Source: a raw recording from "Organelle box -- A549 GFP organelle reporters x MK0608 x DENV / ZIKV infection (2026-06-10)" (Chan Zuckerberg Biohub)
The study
Live A549 human lung adenocarcinoma cells carry one GFP organelle marker and one mCherry virus reporter per well. They are filmed with or without dengue or Zika virus, and with the antiviral MK-0608 (blocks viral genome replication) or its solvent DMSO. The collection allows organelles and reporter to be compared across these arms.

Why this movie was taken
It is one of 16 fields of the dengue plus MK-0608 (30 µM) arm with this marker; the other arms are dengue with DMSO, and uninfected with DMSO or MK-0608. Top left: GFP-TOMM20 (mitochondrial outer membrane), maximum projection that may not span the cells' depth. Top right: label-free phase, one plane. Bottom left: mCherry pAL40, a dengue infection sensor; from general knowledge, not the record, such sensors sit in the endoplasmic reticulum and move into the nucleus once cut by the viral protease. Bottom right: merge, GFP green, mCherry magenta. Spinning-disk confocal, 0.352 µm per pixel, gamma 0.7, fixed contrast; bright parts can saturate. Only 4 frames, at 0, 6, 12 and 18 h after the first; filming began a few hours after virus was added, dose not given. Cells can move, divide or detach unseen between frames. No bleaching, drift or focus correction.

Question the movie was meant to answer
In dengue-exposed cells given MK-0608, do the sensor's location and brightness, the mitochondria or the cells change over 18 h, and if so in which cells and when?

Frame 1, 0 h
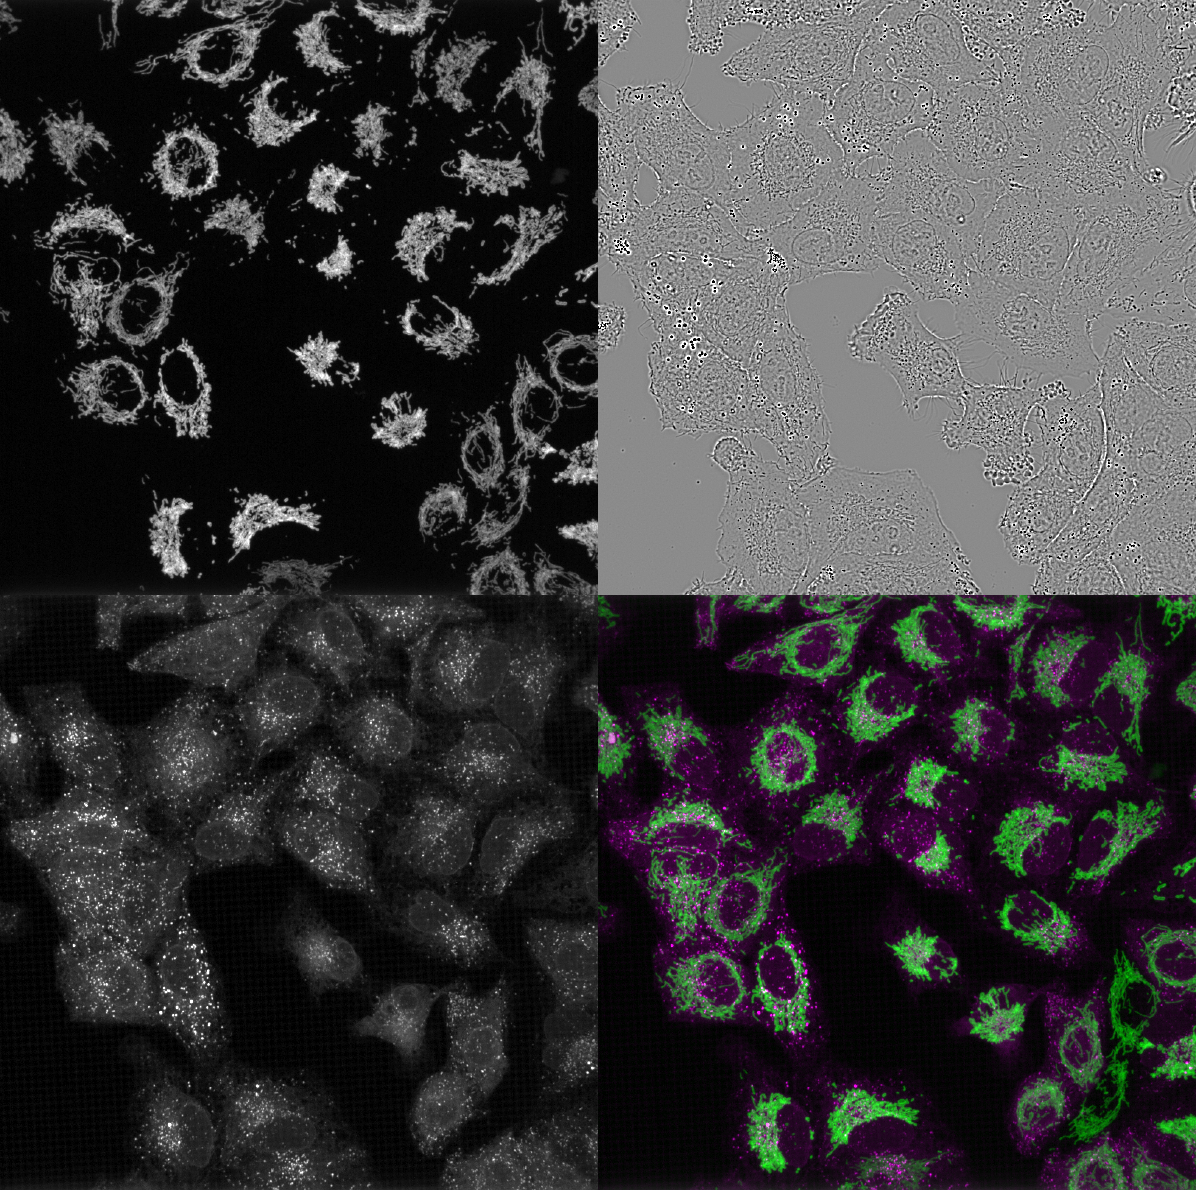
These A549 lung epithelial cells report on two things at once: TOMM20 outlines the mitochondria, and the pAL40 sensor tests for dengue protease. After entry, dengue RNA is translated at the endoplasmic reticulum, and the NS2B-NS3 protease cuts the viral polyprotein. A sensor of this type would be cut too, releasing mCherry to the nucleus. MK-0608, a nucleoside analogue, should stop the polymerase copying the genome but not entry or the first round of translation, so the test is whether enough protease ever builds up to move the sensor.

At this early stage the sensor shows no clear nuclear accumulation: most nuclei are no brighter than the surrounding cytoplasm, where faint diffuse signal is studded with puncta. The puncta are possibly lysosomes, where mCherry resists degradation; one cell at the edge of the central gap has especially large, bright ones. Two neighbouring cells have mitochondria but almost no sensor, so they could not report infection.

The mitochondria form tubular networks that ring the nucleus or cap one side, with tighter clusters and scattered short pieces in some cells. Phase shows mostly flat, spread cells in patches, a few with blebbed or vesicle-filled margins. Without the uninfected arm, none of this variation can be assigned to virus or drug.

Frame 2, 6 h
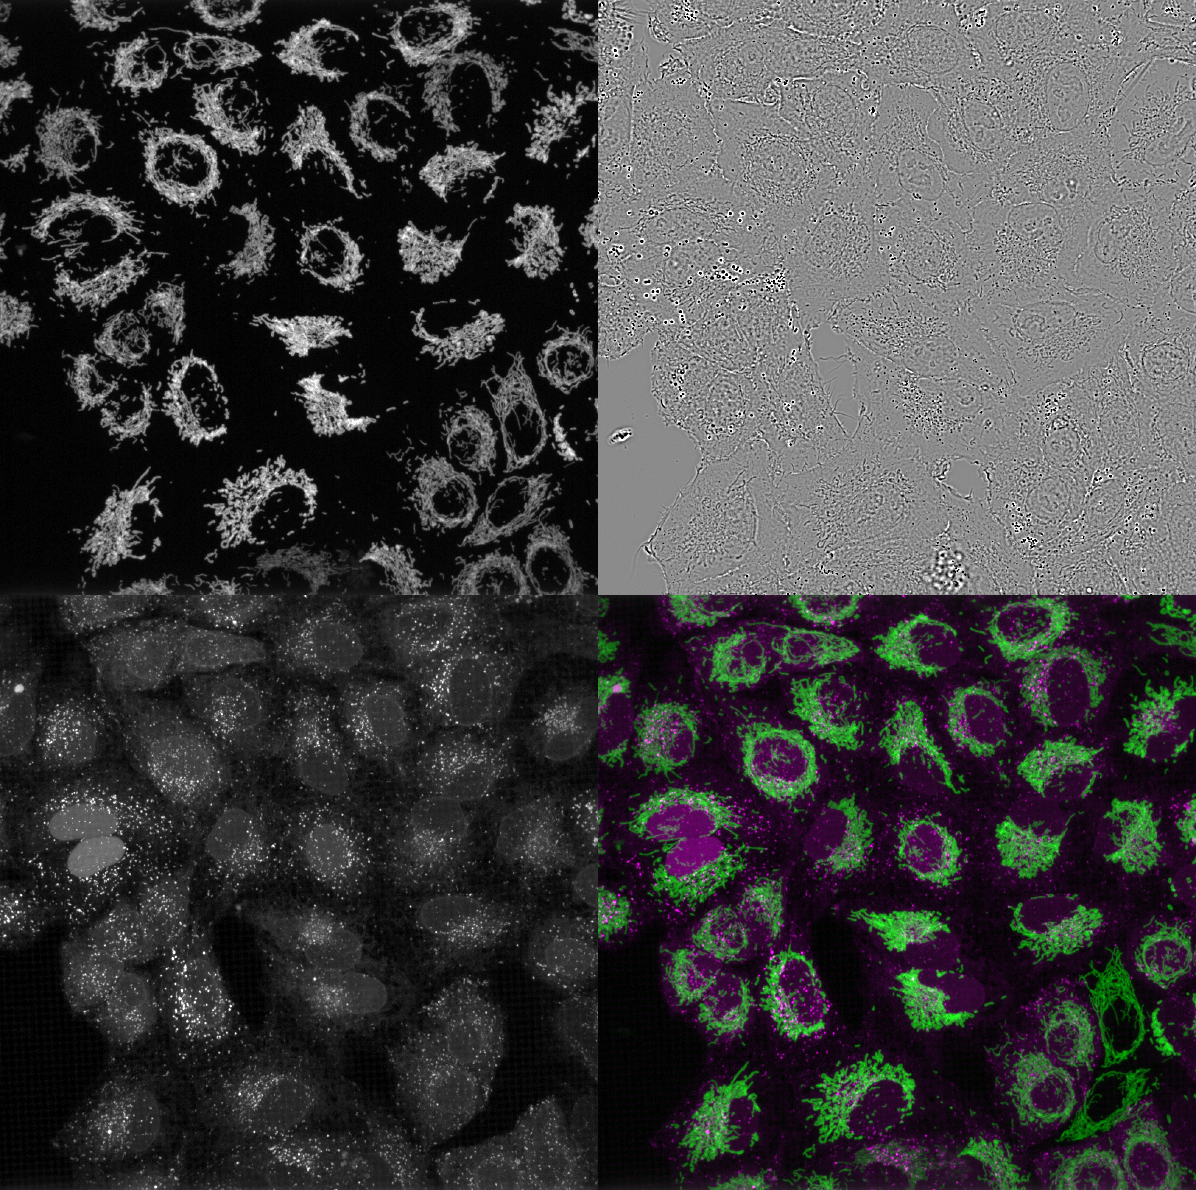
The sensor has now reached the nucleus strongly in one place: two adjacent nuclei at the left of the cell sheet are evenly filled with mCherry and outshine every other nucleus, whereas neither stood out at 0 h. This is what cleavage by dengue protease would produce, probably made from incoming genomes, or from copies made before MK-0608 took full effect. Release without virus is unlikely, since no uninfected field checked, with or without the drug, shows such nuclei. In one dengue field without the drug, twenty to thirty nuclei have already filled by this time, so MK-0608 is probably delaying the response here. The two nuclei belong to touching cells, perhaps sisters, because at 0 h a cell border and separate mitochondrial networks already divided them. Several other nuclei look slightly brighter than their cytoplasm, but uninfected cells overlap this range, so they cannot be called.

The pair's mitochondria remain tubular around the outer sides of the nuclei, so protease activity, if that is the cause, has not visibly fragmented them.

Just below, two larger mitochondrial networks have given way to four smaller ones, probably from unseen divisions. Cells bordering the central gap have spread and largely closed it, so most still behave as healthy epithelium. The sensor-poor pair remains uninformative.

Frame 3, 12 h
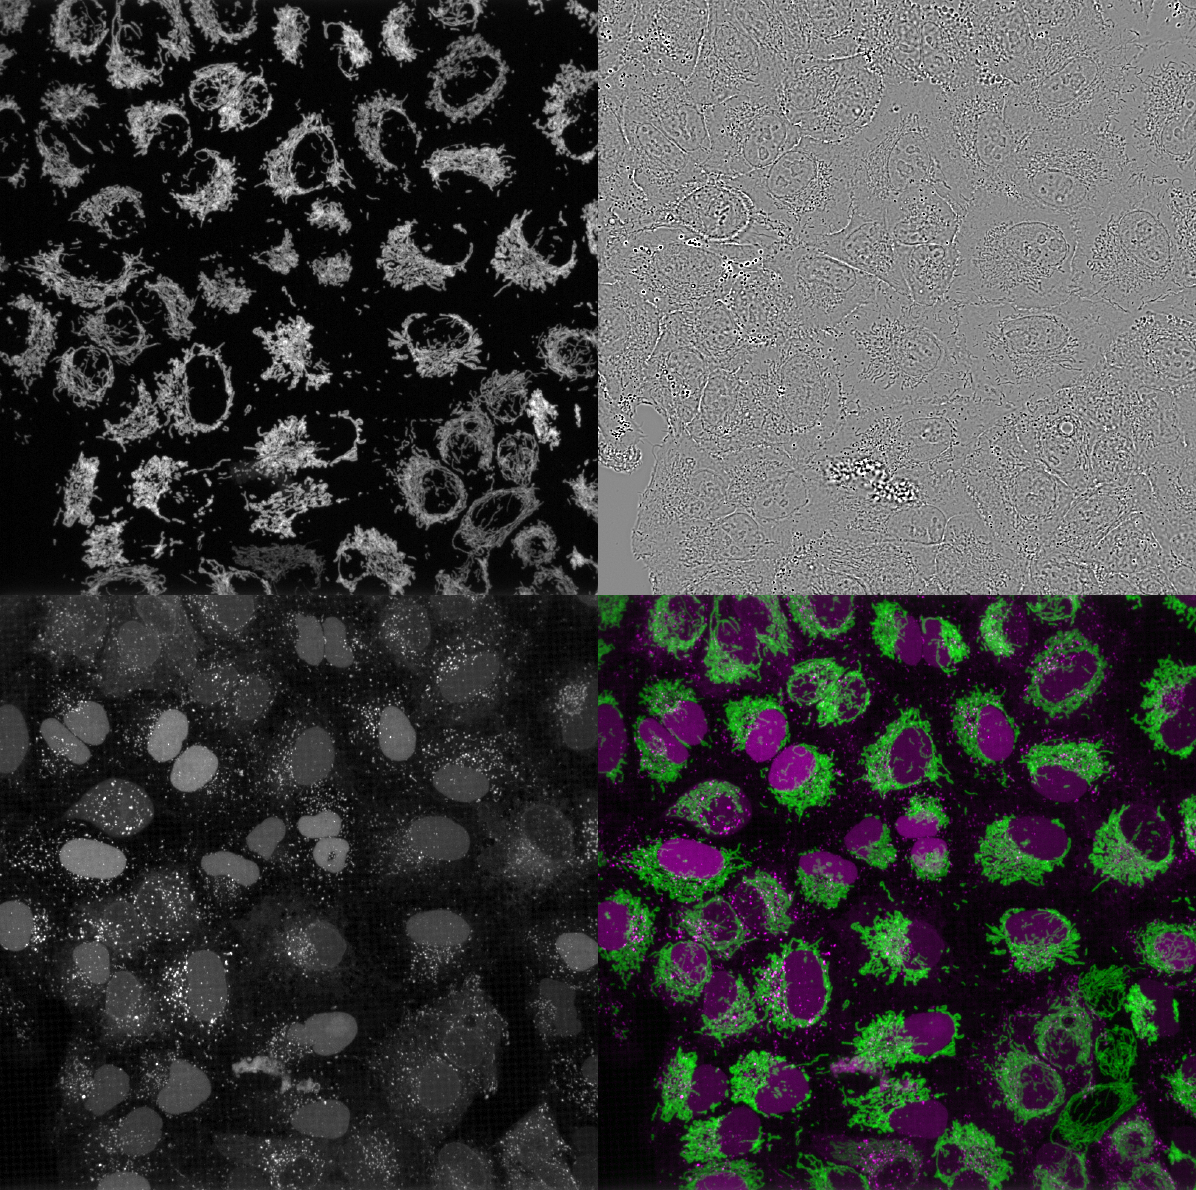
The sensor has now moved into the nucleus in roughly half of the sheet: about thirty nuclei are evenly filled with mCherry while their cytoplasm has dimmed. Total sensor signal in the field has barely risen since 6 h, so existing sensor was probably released and imported rather than newly made. Dengue protease is the likely cause, because uninfected fields, including those given MK-0608, show no such shift at 12 h. Its activity is therefore building despite the drug, through heavy translation of incoming genomes or incomplete inhibition; in other work this compound inhibits dengue only at 5 to 15 µM (PMC4862633), so 30 µM need not be absolute. Such broad timing fits shared early exposure better than later spread.

Non-responders lie in several patches: along the upper left edge, just below the 6 h pair, right of centre and at lower right. One of the sensor-poor cells has probably divided, since three such networks are now present.

Responding cells still divide. One ring-shaped mitochondrial network above the 6 h pair has apparently become two opposed ones, each with a bright nucleus. Of that pair, one bright nucleus remains; the cell beside it has rounded up, holds what looks like a condensed chromosome plate in phase, and has sensor throughout, as expected once the nuclear envelope breaks down in mitosis. Mitochondria stay largely tubular, with no consistent change accompanying nuclear sensor.

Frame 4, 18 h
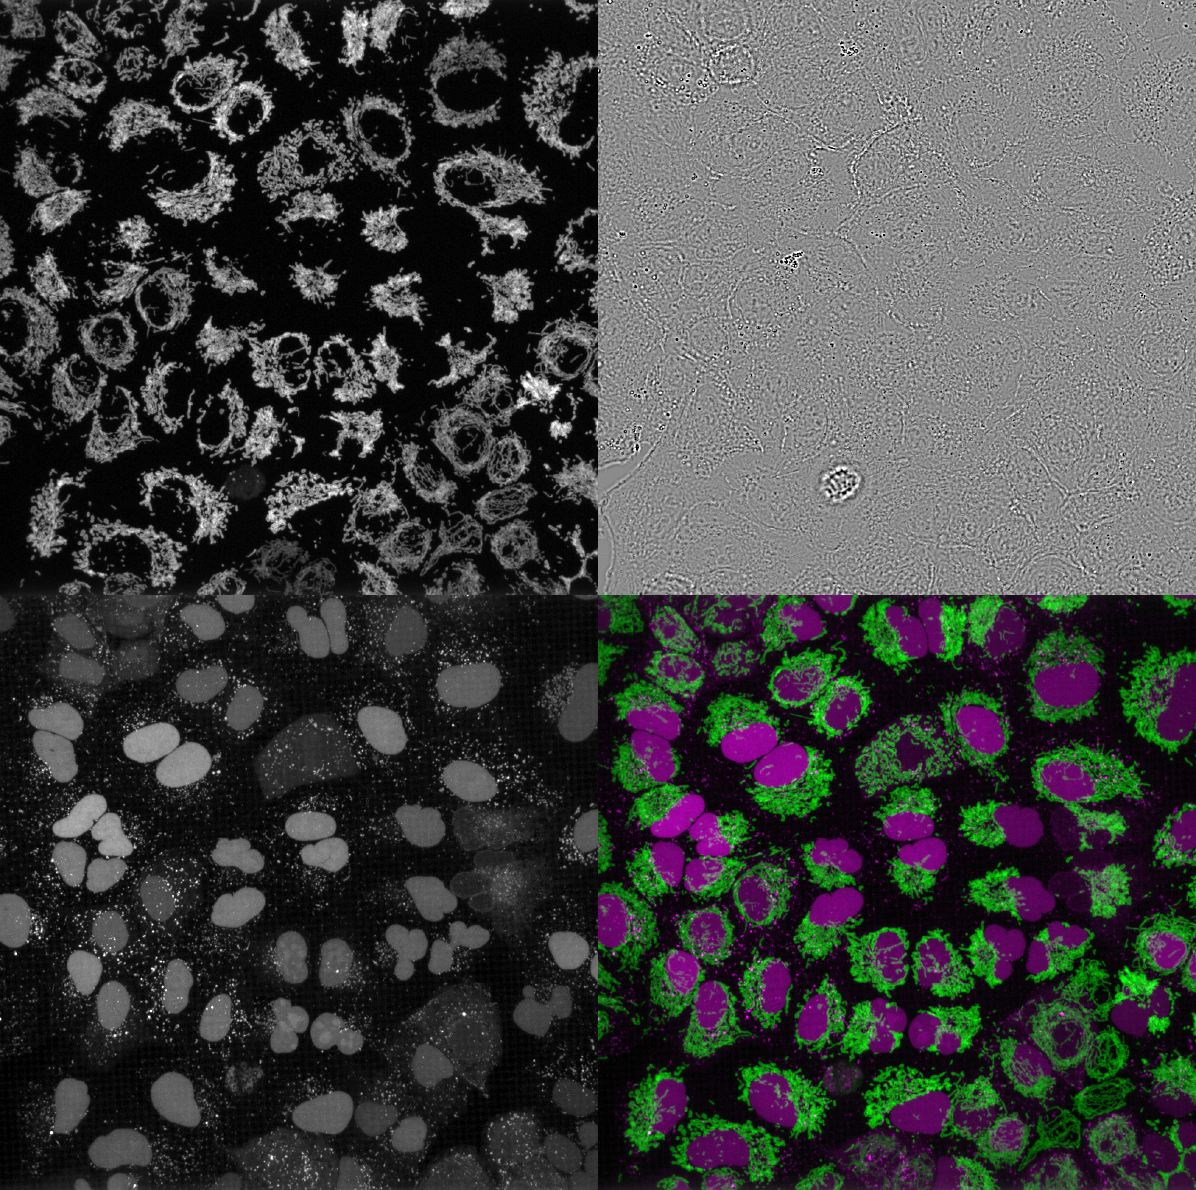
Nuclear sensor is now the rule: about fifty nuclei outshine a nearly emptied cytoplasm, in which mainly puncta remain. In one isolated pair already filled at 12 h, nuclear signal has risen by about a third although little sensor was left to move, so new sensor is probably being made and cut. Dengue protease is the likely cause, because uninfected fields stay unfilled at 18 h; MK-0608 has then not kept it below the sensor's threshold, though this does not measure genome replication. Some cells at lower right, along the lower edge and right of centre still hold cytoplasmic sensor, so the response is not universal.

The 6 h site now holds four clustered bright nuclei, suggesting that both members of the pair divided. Many new pairs show that responding cells still proliferate, and the sensor-poor lineage now numbers about four. One flat cell above centre has sensor spread evenly with no nuclear boundary and short, scattered mitochondria; it is probably a responder in mitosis, though nuclear rupture is possible.

Several nuclei, often in pairs, are notched or multilobed. Virus and drug are not needed for this, since uninfected cells without drug also have lobed nuclei and one weak responder here is lobed too.

Many responders carry shorter, thicker mitochondria than the long, thin tubules of the lower-right cells, but that contrast was present at 0 h and the tubules show no clear shortening since. Two weak responders right of centre also have compact mitochondria, so the shape does not track the response. Widespread death is not evident.

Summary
These A549 cells were exposed to dengue under MK-0608, which should block genome copying but not entry or first-round translation. The viral protease made at the endoplasmic reticulum would cut the pAL40 sensor and send mCherry to the nucleus. At 0 h the sensor is cytoplasmic and punctate, with no clear nuclear accumulation. At 6 h two adjacent nuclei, in touching cells, have filled strongly. By 12 h about thirty nuclei, roughly half, have filled while their cytoplasm dims, and by 18 h about fifty, most of the sheet, have. Redistribution of existing sensor probably explains most of the change to 12 h; nuclei then brighten further, so new sensor probably adds to it. Some cells at lower right, along the lower edge and right of centre keep cytoplasmic sensor, and a sensor-poor lineage cannot report. The cells meanwhile spread over the central gap and multiply, and responders still divide; only isolated debris and one rounded, probably dying cell stand out late. Mitochondria persist throughout; shorter, thicker pieces in many responders were already present at 0 h.

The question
Largely answered for the sensor. Its location clearly changes: two nuclei at 6 h, about half at 12 h, most cells at 18 h, and nuclear signal rises as cytoplasm empties, leaving mainly puncta. Three uninfected fields, two with MK-0608 and one with DMSO, never show this, so infection is the likely cause and 30 µM MK-0608 did not keep protease below the sensor's threshold. In one dengue field with DMSO, twenty to thirty nuclei had filled by 6 h and about forty by 12 h; a second drug-treated field lagged like this one. The drug therefore probably delays the response by about 6 h, but this rests on one well and one or two fields per arm. In a related sensor without drug, nuclear signal began about 8 h after infection and was half-maximal at about 14 h (PMC9640912). Whether genome replication fell is not measured. Cells increase in number without widespread death, and no mitochondrial change can be tied to the response.

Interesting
First, notched or multilobed nuclei become conspicuous by 18 h, often in matching pairs. Uninfected cells with and without drug have them too, so they probably belong to this cell line, and filling with sensor makes them easier to see. I am confident of the shapes, less so of any increase. Counting them in all four arms with a DNA stain would test it.

Second, many weak responders at lower right share long, thin mitochondria, as does the sensor-poor lineage, and a non-responding island in the DMSO dengue field looks similar. Two weak responders right of centre have compact mitochondria, so the link is incomplete. Clones may differ in susceptibility or sensor expression; confidence is low to moderate. NS3 and double-stranded RNA staining would separate uninfected cells from infected cells that fail to report.

Third, the short, thick mitochondria of many responders need neither virus nor drug. Compact networks also occur in uninfected DMSO cells here, and A549 cells often carry swollen mitochondria in ordinary culture (PMC7993880). A drug effect remains possible, since 2′-C-methyl-ATP can terminate mitochondrial RNA synthesis in vitro (PMC3499576), but MK-0608 itself was not tested there. Mitochondrial transcript levels in uninfected cells with MK-0608 would test it.

